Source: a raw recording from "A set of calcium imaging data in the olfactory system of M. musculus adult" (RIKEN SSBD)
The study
In vivo two-photon GCaMP imaging of the adult mouse olfactory system (sensory neurons, their axon terminals in glomeruli, and mitral/tufted cells), comparing activity during nasal airflow and during odors at several dilutions.

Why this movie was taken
It is one recording of that collection, from the olfactory bulb: mitral/tufted cells, inferred to be their dendrites in glomeruli. The odor is benzaldehyde 1:10000 with periodic airflow, one artificial sniff per 0.6 s (both inferred from labels and signals); a companion recording uses continuous airflow. GCaMP (variant not recorded) brightens when calcium rises. Both panels show the same 509 x 24 µm strip, 0.66 µm per pixel. Top: fluorescence in gray. Bottom: dF/F against the mean of 41-46 s, blurred: black no change, red +30%, yellow +80%, white +150% or more, blue -25%, cyan -50%. There are 188 frames, 0.106 s apart, each the mean of 3 scans, covering 41.0-60.8 s of a 315 s recording. Stimulus times are not recorded; the first of six odor presentations is inferred to start at about 48 s. Motion and bleaching are uncorrected, and no breathing trace is available.

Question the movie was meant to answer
Does calcium in the strip change with the sniff cycle or around the inferred odor time, and if so where, when and in which direction?

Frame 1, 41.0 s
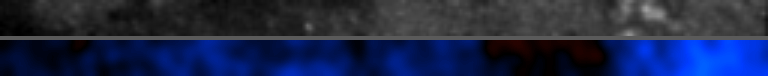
The strip crosses the olfactory bulb's input layer, where mitral and tufted cells probably spread their dendritic tufts inside glomeruli. From other work, sensory neurons carrying the same odorant receptor converge on a glomerulus and release glutamate onto these tufts. Depolarization then admits calcium through voltage-gated channels and NMDA receptors, and GCaMP brightens. Local interneurons restrain both the sensory terminals and the tufts, so a glomerulus can be excited or suppressed. Airflow alone also locks sensory neurons to each sniff, at least partly by mechanosensation [PMC7378796], so artificial sniffs can drive the bulb without odor. The experiment asks how dilute benzaldehyde changes activity already paced by periodic airflow.

No odor is expected for about 7 s. Calcium is below its 41–46 s average along most of the strip, most deeply, by about a quarter, in the last 65 µm or so, and by about 15% in the brightest clustered processes (perhaps including tufted cell bodies) beside it. A neighboring stretch about 80 µm long sits at its average, so the dendrites are not all in the same state. Because that average probably includes sniff-driven peaks, the low regions may be in a trough between sniffs, with neighboring glomeruli differing in phase or drive. One frame cannot show a rhythm, and tissue movement could also produce patchy dimming.

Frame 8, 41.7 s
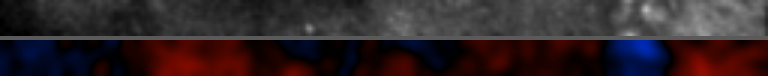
Calcium in the dendrites completes roughly one cycle in 0.6 s, as expected if each artificial sniff drives the bulb without odor. The last 65 µm or so, beyond the bright clustered processes, climbs from its trough to about 30% above average in 0.2 s. It falls back over the next 0.4 s and is rising again by 41.7 s. A quick burst of sensory glutamate, followed by calcium clearance, probably shapes this rise and fall.

Neighbors keep different phases. The clustered processes peak about 0.1 s later and are still low as the next rise begins. The 80 µm stretch beside them dips about 3% after the far end peaks, then rises to about 9% at 41.6 s, while the far end is in its trough. That stretch is therefore out of step with its neighbors. In other work, stronger inhibition of mitral than tufted cells makes the two lock differently to odorless sniffs [PMC7378796]; something similar could stagger these regions, as could sensory input arriving at different times. The processes hold their positions, which argues against sideways movement, but axial movement and chance remain possible after one cycle.

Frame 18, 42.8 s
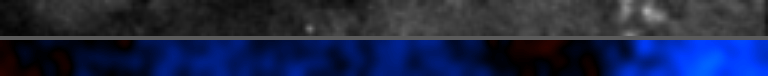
The dendrites repeat the calcium cycle twice more, so about 0.6 s pacing now looks more like sniff drive than chance. In the far end, calcium swings from roughly a fifth below average to a fifth above within 0.2 s, then falls to about a quarter below over 0.3 s. This rise and fall fits a brief glutamate burst followed by clearance.

The regional order also holds. The clustered processes again peak after the far end in the first cycle, at 42.0 s, and hold their second peak at 42.5–42.6 s as the far end falls. The 80 µm stretch beside them stays weakly opposed, by only 2–3%, slightly low during its neighbors' peaks and slightly high during their troughs, and a border separates it from a stretch on its other side that rises about 14%. Toward the opposite end, another stretch rises first, at 41.7 and 42.3 s. These stable domains are probably glomeruli with different sensory drive or inhibition. Opposed signs across fixed borders weaken a uniform movement artifact, but local axial motion locked to airflow remains possible.

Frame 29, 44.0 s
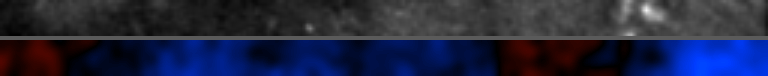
The dendrites run through two more sniff-like cycles, still before the expected odor, and the order in which regions rise becomes clearer. A stretch roughly 100–160 µm from the strip's dim end leads. At 43.5 s its calcium is already at its peak, about 14% above average, while the far end is only partway up and the clustered processes are still low. The clustered processes follow, peaking near 43.1 and 43.8 s, and in the first of these cycles a mid-strip stretch peaks with them. Sensory axons reaching different glomeruli probably fire at different times in the airflow, and local inhibition may add delay.

The first 45 µm or so behaves like a second opposed domain, dipping at 43.0 and about 43.7 s, rising to about 13% at 43.4 s and more weakly at 44.0 s, so the 80 µm stretch is not unique. Such opposition could mean sniff-locked inhibition followed by release, or simply excitation arriving half a cycle late; calcium alone cannot separate these. By 44.0 s most regions are back in their trough, with no sustained shift.

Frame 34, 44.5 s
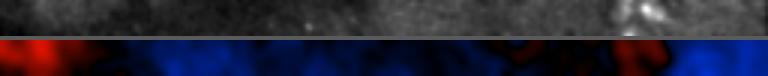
The dendrites complete another sniff-like cycle, still before the expected odor, and activation jumps between separated domains rather than spreading along the strip. The leading stretch, 100–150 µm from the dim end, begins to rise at 44.1 s. The opposite far end then climbs from about a fifth below average to a fifth above within roughly 0.1 s, and the clustered processes and mid-strip stretch peak at 44.3–44.4 s. This order fits separate sensory inputs with their own delays better than a travelling wave or a uniform tissue shift.

The first 45 µm comes last, reaching about 17% above average at 44.5 s after only a shallow dip. That tall, late rise makes delayed excitation somewhat more likely there than simple release from inhibition, although low baseline fluorescence exaggerates percentage changes. The 80 µm stretch beside the clustered processes only wavers by a few percent, again dipping as its neighbors peak, so inhibition remains plausible there.

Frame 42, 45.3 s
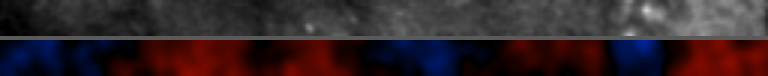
The dendrites go through one more full sniff-like cycle and start the next, still before the expected odor. The far end's calcium is about a quarter below average at 44.6 s, 25% above at 44.8 s and back in its trough at 45.2 s. The clustered processes again lag, peaking near 44.9 s. At 45.3 s the leading stretch and far end have risen again, while the clusters and mid-strip stretch remain low, so the activation order holds.

The 80 µm stretch beside the clusters opposes its neighbors, low by only 1–2% at 44.8–44.9 s and rising about 9% at 45.2 s, when they are lowest. Its rise comes just before the far end's next one. Sniff-locked inhibition followed by release fits, but so does excitation arriving early in the sniff.

The first 45 µm breaks the pattern: after its tall rise at 44.5 s it falls and stays mostly slightly low, with no matching peak near 45.1 s. Its drive is probably weak or variable, and noise looms larger in such dim tissue.

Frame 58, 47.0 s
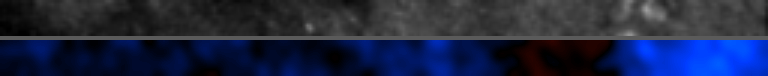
The dendrites keep cycling at the sniff pace, with odor still not expected, and the main domains repeat their cycle closely. The far end's calcium falls to about a quarter below average at 45.8 s, reaches about 20% above at 46.0–46.1 s, is a quarter below again at 46.4 s and peaks near 24% at 46.6 s. At 47.0 s it is back at a quarter below, as fast clearance between sniff-driven bursts would produce. Its steep rise means that frames one cycle apart can catch it in different states; peak size and spacing hardly change, so the drive is steady there.

The 80 µm stretch still opposes the clustered processes, about 6% high at 45.9 s, when they are lowest, and 3% low at 46.2 s, when they are high. The first 45 µm rises about 20–25% at 46.3–46.4 s, its strongest response so far, yet shows nothing comparable at 45.7–45.8 s, which supports intermittent drive there. The broad dip at 47.0 s looks like another trough, not sustained suppression, since most domains were elevated 0.3 s earlier.

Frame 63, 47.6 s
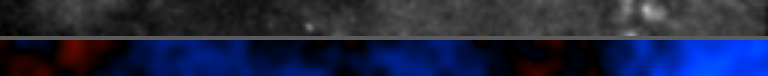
The dendrites complete another sniff-like cycle, one of the last before the expected odor at about 48 s, so it serves as a close reference for any odor effect. From the shared trough at 47.0 s, calcium rises in the leading stretch and the far end within the same 0.1 s, to about 10–13% above average. The leading stretch is already fading at 47.2 s, as the far end peaks near 23%. The mid-strip stretch peaks at about 47.3 s and the clustered processes at about 47.4 s, though by only 6%. Most domains are low again by 47.6 s, with the far end about a quarter below average, which fits brief sensory drive followed by fast clearance.

The 80 µm stretch beside the clusters again dips slightly while its neighbors peak, then recovers as they fall. The first 70 µm or so, low early in the cycle, is only patchily high, by about 5%, at 47.6 s while most other domains are falling. The large late rise seen a cycle and a half earlier therefore does not recur, so excitation there is intermittent or very weak.

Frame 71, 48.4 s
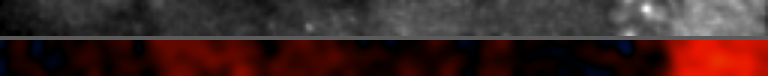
The dendrites still follow the sniff-like cycle as the expected odor time passes, with no clear added response. The leading stretch rises first at 47.7 s, while the clustered processes and far end remain low. By 47.9 s the clusters, far end and mid-strip stretch are elevated. At 48.0 s the far end is back near its average but the clusters are still about 15% high, in keeping with their usual lag.

The next cycle repeats this order: the leading stretch is about 10% up by 48.3 s while the clusters dip, then the far end jumps to roughly 30% above average at 48.4 s, stopping sharply at the clusters' border. That peak lies within the pre-odor range, so sniff-driven sensory input explains it without benzaldehyde. The odor may not yet have arrived, or may drive these glomeruli weakly.

The 80 µm stretch remains weakly opposed to the clusters, and the first 60 µm or so rises late, by up to about 10% at 48.2 s, so local timing is largely unchanged too.

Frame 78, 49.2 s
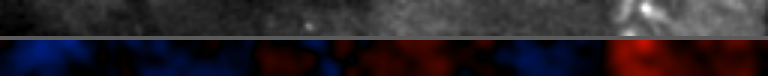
The dendrites keep to the sniff-like cycle about a second past the expected odor onset, and no excitation exceeds the pre-odor range. The far end's calcium falls from its 48.4 s peak to about a quarter below average at 48.8 s, a trough like the one at 47.0 s. It rebounds to about 16% above average within 0.1 s, peaks near 20% at 49.1 s, and has mostly subsided by 49.2 s.

The clustered processes rise only about 6% after the 48.4 s peak, then recover to about 14% above average at 49.2 s, again lagging the far end. They showed an equally weak peak at 47.4 s, so this is cycle-to-cycle variation rather than an odor effect. The 80 µm stretch still opposes them, about 5% high at 48.8 s and slightly low at 49.1–49.2 s.

The first 45 µm stays roughly 5% low from 48.8 to 49.2 s while other domains change sign. Odor-evoked inhibition could begin this way, but this dim region dipped as much before the odor too, so further cycles must show whether it persists.

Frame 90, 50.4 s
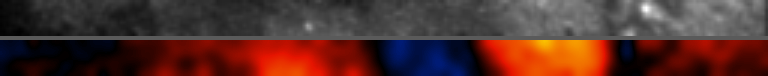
Benzaldehyde has probably reached the bulb: calcium surges well above the pre-odor range now appear in selected domains at the sniff pace. The 80 µm stretch beside the clusters, previously weak and opposed, rises about 30% at 49.4 s while the far end is still in its trough. Its core reaches 150% or more at 49.5 s, falls almost to baseline (about 7%) by 49.9 s, then surges to 150% or more again at 50.1–50.2 s. The leading stretch starts with it and peaks near 80 and 70% in the two surges. The far end follows up to 0.2 s later, near 115% at 49.7 s and 80% at 50.2 s, keeping its usual delay. Odor-sensitive axons probably fire as each sniff, or each odor pulse, delivers odorant, and calcium clears in between.

Selectivity is sharp. The mid-strip stretch loses its usual sniff peak, staying low or near average, while the clusters keep cycling at about their usual size and time, near 12% at 49.7 and 50.3 s. Inhibition from excited glomeruli could explain the mid-strip loss, as could reduced sensory input. Fixed borders argue against motion. The 80 µm stretch's earlier opposition therefore did not mean it lacked excitatory input, and the first 45 µm rises about 15% at 49.9 s, weakening sustained inhibition there.

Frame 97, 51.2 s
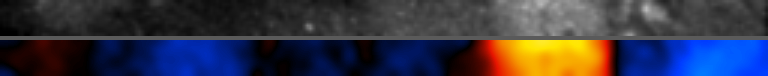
The dendrites now separate into one strongly odor-driven domain and others that respond weakly or lose their sniff peaks. In the 80 µm stretch beside the clusters, calcium climbs from about 45% at 50.4 s to 150% or more at 50.6–50.8 s, drops to roughly 40% at 51.1 s, then rises again at 51.2 s. It leads the far end, which is below average as that peak begins and deepest, about 28% low, as the next rise begins. Its incomplete troughs suggest that sustained odor drive, or calcium outlasting the sniff, now underlies the rhythm.

The leading stretch, strong in both earlier surges, shows no sniff peak at all, sinking from near average at 50.5 s to about 15% low at 51.2 s. The far end's peak also shrinks, to about 4%. In other work, adaptation across successive inhalations is common, and suppressed calcium in these cells usually comes with reduced glutamate input rather than lateral inhibition [PMC8059884], so falling sensory drive is a strong candidate here. A neighboring domain, 165–245 µm from the dim end, still reaches about 30% at 50.8 s, more at its core, then fades by 51.1 s.

The clusters peak near 19% at 51.0 s and the mid-strip stretch regains a full peak, about 17% at 50.9 s, so any inhibition there was brief.

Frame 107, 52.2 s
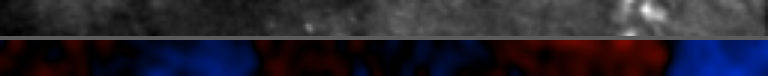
The odor-driven domain is losing its extra drive, and the dendrites are returning toward the sniff-only pattern. In the 80 µm stretch beside the clusters, a fourth burst peaks near 70% at 51.3 s and sinks to about 14% by 51.6 s. The next, at 51.8 s, reaches only about 32%, and by 52.2 s little remains. Odorant has probably been withdrawn, though receptor adaptation or feedback inhibition could also shrink successive bursts. Each burst still peaks while the clusters and far end are near their troughs, so the stretch kept its early place in the sniff cycle throughout.

The leading stretch misses another sniff peak, staying 11–16% low until 51.8 s, then rises to about 10% above average at 51.9–52.0 s. Recovery as the strong domain wanes fits lifted inhibition, but receptors recovering from adaptation could do the same.

The far end still cycles, yet its peaks are only about 5% at 51.4 s and 13% at 52.0 s, well below its usual 20–30%, while its troughs are as deep as ever. The clusters again lag it at their usual size, about 16% at 51.5 s.

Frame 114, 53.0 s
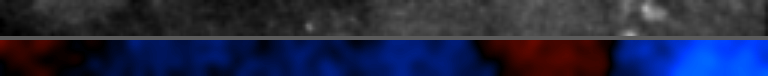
The dendrites return to a sniff-like cycle shared by most domains, with only a trace of possible odor drive left. From a trough at 52.3–52.4 s, with the far end about a quarter below average, the leading stretch jumps first, to about 28% at 52.5 s. That is more than twice its usual pre-odor peak of about 11%, so this domain has not merely recovered but responds more strongly to the sniff. The clusters and far end follow at 52.7 s, near 17% and 14%, with the mid-strip stretch near 10%. The far end is near average by 52.8 s while the clusters remain high, so their usual lag holds. Receptors regaining sensitivity, inhibition lifting, or odorant still clearing from the nose could raise the leading stretch; none can be isolated here.

The 80 µm stretch again rises early, to about 19% at 52.4 s while the far end is at its lowest, then falls as its neighbors peak. That exceeds its pre-odor swings and resembles its early rise at 49.4 s, so residual benzaldehyde may still drive it. Early excitation could therefore explain its opposed phase, with or without inhibition. By 53.0 s it is only about 7% high, and the far end is again about a quarter low.

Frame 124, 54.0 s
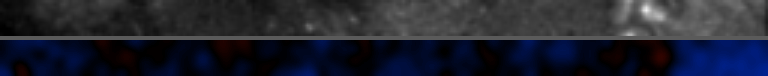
The odor-driven domain has lost its last clear extra drive, and the dendrites run about two more sniff-like cycles. In the 80 µm stretch beside the clusters, calcium falls from about 9% high to average by 53.3 s. It is only about 5% high at 53.6–53.7 s, when the clusters are lowest, so its weak opposition has returned to its pre-odor size.

The leading stretch now responds most strongly, reaching about 30% above average at 53.2 s and 26% at 53.7–53.8 s, two to three times its usual pre-odor peaks. Its sniff response, lost during the later odor bursts, therefore returns enlarged. Release from inhibition, receptors overshooting as they recover from adaptation, or traces of odorant leaving the nose, as inferred for small transients just after odor in other work [PMC6597857], could produce this rebound. At 53.7 s the leading stretch is already high while the far end is only near average, so the pre-odor order holds.

The far end's peaks are a little small, about 16% then 20%, but climbing back; its troughs, 20 to 29% low, are ordinary. The clusters still lag, with peaks of about 13 and 9%, within their usual range.

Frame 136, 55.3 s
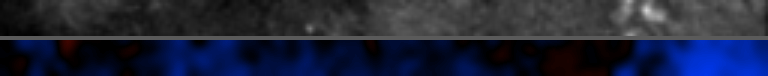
The dendrites have largely regained the sniff-only pattern, completing two similar cycles with no new odor-like surge. The far end swings from about a quarter low at 54.2 s to roughly 20% high at 54.5 s, close to its pre-odor size. The clusters stay slightly high at 54.7 s, after the far end has fallen below average, so their lag persists. One change remains: the leading stretch still peaks near 25% at 54.4 and 55.0 s, about twice its pre-odor response, as the enhancement that followed the odor outlasts it by seconds.

The 80 µm stretch beside the clusters rises early, about 8–10% at 54.2 and 54.9 s, while the clusters and far end are low. It is back near average by 54.5 and 55.1 s, yet the leading stretch stays high. Early sensory excitation cut short by inhibition from later-firing glomeruli would fit, as would a brief early input alone. Its rises match its largest pre-odor ones, so residual odor is not needed to explain them.

The mid-strip stretch, low in the first odor surge, reaches about 15% at 55.1 s, so its sniff drive is intact.

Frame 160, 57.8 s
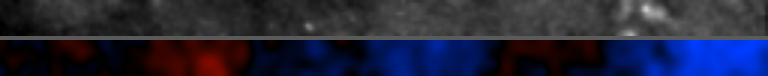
The dendrites stay in the sniff-paced state, and no new odor-like surge appears by 57.8 s. The far end's calcium is about a quarter below average in each trough, as at 55.4, 56.6 and 57.8 s, roughly two sniff periods apart, and about 29% high at 57.4 s, so its full pre-odor swing persists. The leading stretch keeps an enlarged sniff response, peaking at about 18–23%, though less than it did in the first seconds after the odor.

The activation order also holds. At 56.1–56.2 s the leading stretch is already about 23% high and the far end about 14%, while the clusters sit near average. At 57.0 s the clusters and mid-strip stretch are still about 5% high, after the far end has dropped slightly below average.

The 80 µm stretch dips slightly at 55.7 and 57.4 s, when the clusters are high, and rises only about 6% at 56.1 and 56.6 s, when the far end is low. Its odor-driven input has probably ended, leaving its usual weak sniff drive, inhibition, or both. The first 45 µm again rises late in one cycle, about 15% at 57.1 s, without comparable peaks in most others.

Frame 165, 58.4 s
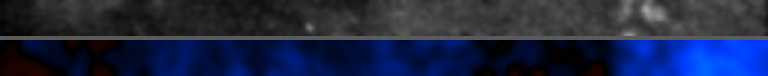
The dendrites run through most of another sniff-paced cycle, with no sign of renewed odor drive. The leading stretch is already rising at 57.8 s and peaks near 18% above average at 58.0 s, still above its pre-odor size. The far end then jumps from about a fifth below average to 17% above within 0.1 s. It takes the next 0.4 s to sink to about a quarter below, as a brief sensory burst followed by slower calcium clearance would produce. The clusters and mid-strip stretch peak near 58.1 s, and the clusters are still about 5% high at 58.2 s, when the leading stretch is back near average.

The 80 µm stretch beside the clusters is at about its average at 57.8 s, slightly low as its neighbors peak, and near average again by 58.4 s. Its dip as they peak has therefore outlasted the odor surge, so local wiring or input timing probably sets it. The far end's peak, about 19%, is modest, but within ordinary cycle-to-cycle variation.

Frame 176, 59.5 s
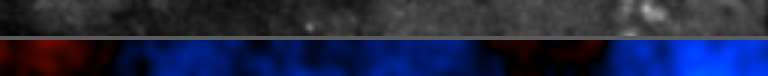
The dendrites complete two more sniff-paced cycles with no renewed odor surge, so the input layer remains in its airflow-driven state about 9 s after the first strong response. The far end swings from about a quarter below average at 58.4 s to 24% above at 58.6 s, then falls about a quarter below by 59.0 s. Its next rise is just as large, about 25% at 59.2 s, before it drops again by 59.5 s, so sniff drive there is steady.

The second cycle shows the order well: at 59.1 s the leading stretch is already about 17% high while the clusters are still below average; the mid-strip stretch and then the clusters follow at 59.2–59.3 s. Different sensory delays, perhaps sharpened by inhibition, would do this.

The 80 µm stretch is about 4% high at 59.0–59.1 s and back at average by 59.2–59.3 s, as the clusters rise. That fits weak early excitation cut short by inhibition, though a brief early input alone would suffice. The first 50 µm or so rises late, only about 5–10% at 59.5 s, consistent with its weak, intermittent drive.

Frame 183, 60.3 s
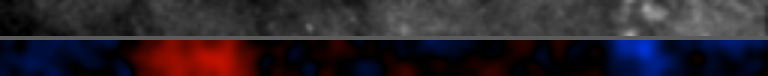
The dendrites complete one more sniff-paced cycle and begin another, still without a renewed odor surge. The leading stretch starts to rise at 59.7 s, while the clusters are at their lowest. The far end then jumps from about 16% below average to 20% above within 0.1 s, and the clusters and mid-strip stretch peak at 59.9–60.0 s. The far end falls to about a quarter below average by 60.2 s. At 60.3 s the leading stretch is again about 18% high, while the far end has only reached average and the clusters remain low. Staggered sensory input, probably shaped by local inhibition, still explains this order.

The 80 µm stretch rises about 6% at 59.7 s, before its neighbors, but stays near average at 60.2–60.3 s, so its early excitation is weak and variable. The first 45 µm is about 5% high at 59.5 and 60.1 s, one sniff apart, and low as the others rise. Its late drive may recur on successive sniffs, but at this size noise or delayed release from inhibition would look the same.

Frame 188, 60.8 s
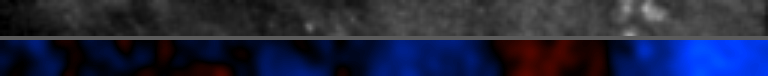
The dendrites finish with one more complete sniff-paced cycle, back in the airflow-driven state. With the leading stretch already high, the far end jumps from slightly below average to about 24% above within 0.1 s, at 60.4 s. It is below average by 60.6 s and about a quarter low at 60.8 s, while the clusters peak only at 60.6 s. The first 60 µm or so also rises late, about 5% at 60.6 s. The 80 µm stretch is slightly low at 60.4–60.6 s, then about 5% high at 60.8 s as its neighbors reach their trough.

Across the movie, calcium follows the sniffs in most domains, each with its own timing, probably set by sensory delay and local inhibition. Around the inferred odor time, about 49.4–52 s, the 80 µm stretch was strongly and reversibly excited, while the leading stretch lost its sniff peaks after two surges and then came back stronger, from about 11% before odor to 30% at 53.2 s and still about 18% at the end. One presentation without recorded stimulus times cannot prove benzaldehyde caused this, nor separate inhibition from receptor adaptation.

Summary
Mitral and tufted cells probably receive glutamate from sensory axons in glomeruli, and their calcium reports that input after local inhibition has shaped it. From 41 to about 49 s, most dendritic domains cycled every 0.6 s, as expected if each artificial sniff drives sensory neurons without odor. A leading stretch rose about 0.06 s before the far end, and the clustered processes lagged it by about 0.08 s. An 80 µm stretch beside the clusters swung only a few percent, opposed to them and about 0.2 s ahead of the far end.

From 49.4 s that stretch was strongly excited in one burst per sniff, reaching 150% or more at 49.5, 50.1–50.2 and 50.6–50.8 s. It fell almost to baseline after the first burst but not after the next two. The leading stretch and far end joined the first two surges, then lost most of their sniff peaks for about two cycles. The mid-strip stretch missed its peaks during the first two surges and regained them by 50.9 s; the clusters cycled as usual. The extra drive faded through smaller bursts at 51.3, 51.8 and 52.4 s and was gone by about 54 s. Sniff-paced cycling continued to 60.8 s with the regional order restored, but the leading stretch's sniff peaks stayed enlarged, from about 11% before odor to 30% at 53.2 s and 18% at 60.3 s.

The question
The movie answers largely yes. Calcium changes at the sniff pace: the far end swings from roughly 27% below average at 44.6 s to 25% above at 44.8 s, and similar cycles persist to 60.8 s. Under continuous airflow, the companion recording of the same strip almost lacks this rhythm (about 1% at the sniff frequency in the far end, against 24% here), so airflow pulses, not ongoing network rhythm, set it. Regional timing differs; at 45.3 s the far end is high while the clusters are low.

Around the inferred odor time, the 80 µm stretch rises strongly at 49.4–51.4 s. The mid-strip stretch is low or flat during the first two surges, and the leading stretch is 5–16% low at 50.6–51.8 s. The companion shows surges in the same domains at nearly the same time, followed by a dip of about 10% in the leading stretch, which supports an odor cause. Its bursts, also 0.5–0.7 s apart without sniff pulses, suggest that the odor itself may be pulsed, so burst pacing cannot be credited to the sniff alone. No stimulus or breathing trace exists, and axial motion is uncorrected.

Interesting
1. The most odor-driven domain was weakly opposed to the clusters before odor and afterward, and its odor bursts also came early, ahead of the far end (41.6, 49.4, 51.8 and 54.9 s). Weak early excitation, perhaps cut short by inhibition, could explain all three. The timing is fairly certain; its mechanism is not. Imaging sensory terminals and dendrites together, with local inhibition blocked, would test it.

2. The leading stretch joined two surges, lost its sniff peaks while its neighbor stayed active, then responded to sniffs two to three times more strongly, fading over about 8 s. This could be lateral inhibition with release, receptor adaptation with an overshoot, or odorant lingering in the nose. Suppressed calcium in these cells usually accompanies reduced glutamate input [PMC8059884], which favors a sensory cause. The sequence is clear here, and the dip recurs in the companion. Repeated presentations with glutamate imaging at this glomerulus, and selective silencing of the strong one, could separate these.

3. The first 45 µm or so rises late and only in some cycles (about 23% at 46.4 s, nothing at 45.8 s). Near-threshold sensory drive is possible, but confidence is low because dim tissue exaggerates noise. Varying airflow strength while recording sniff timing, with a calcium-insensitive reference signal to control for motion, would test this.

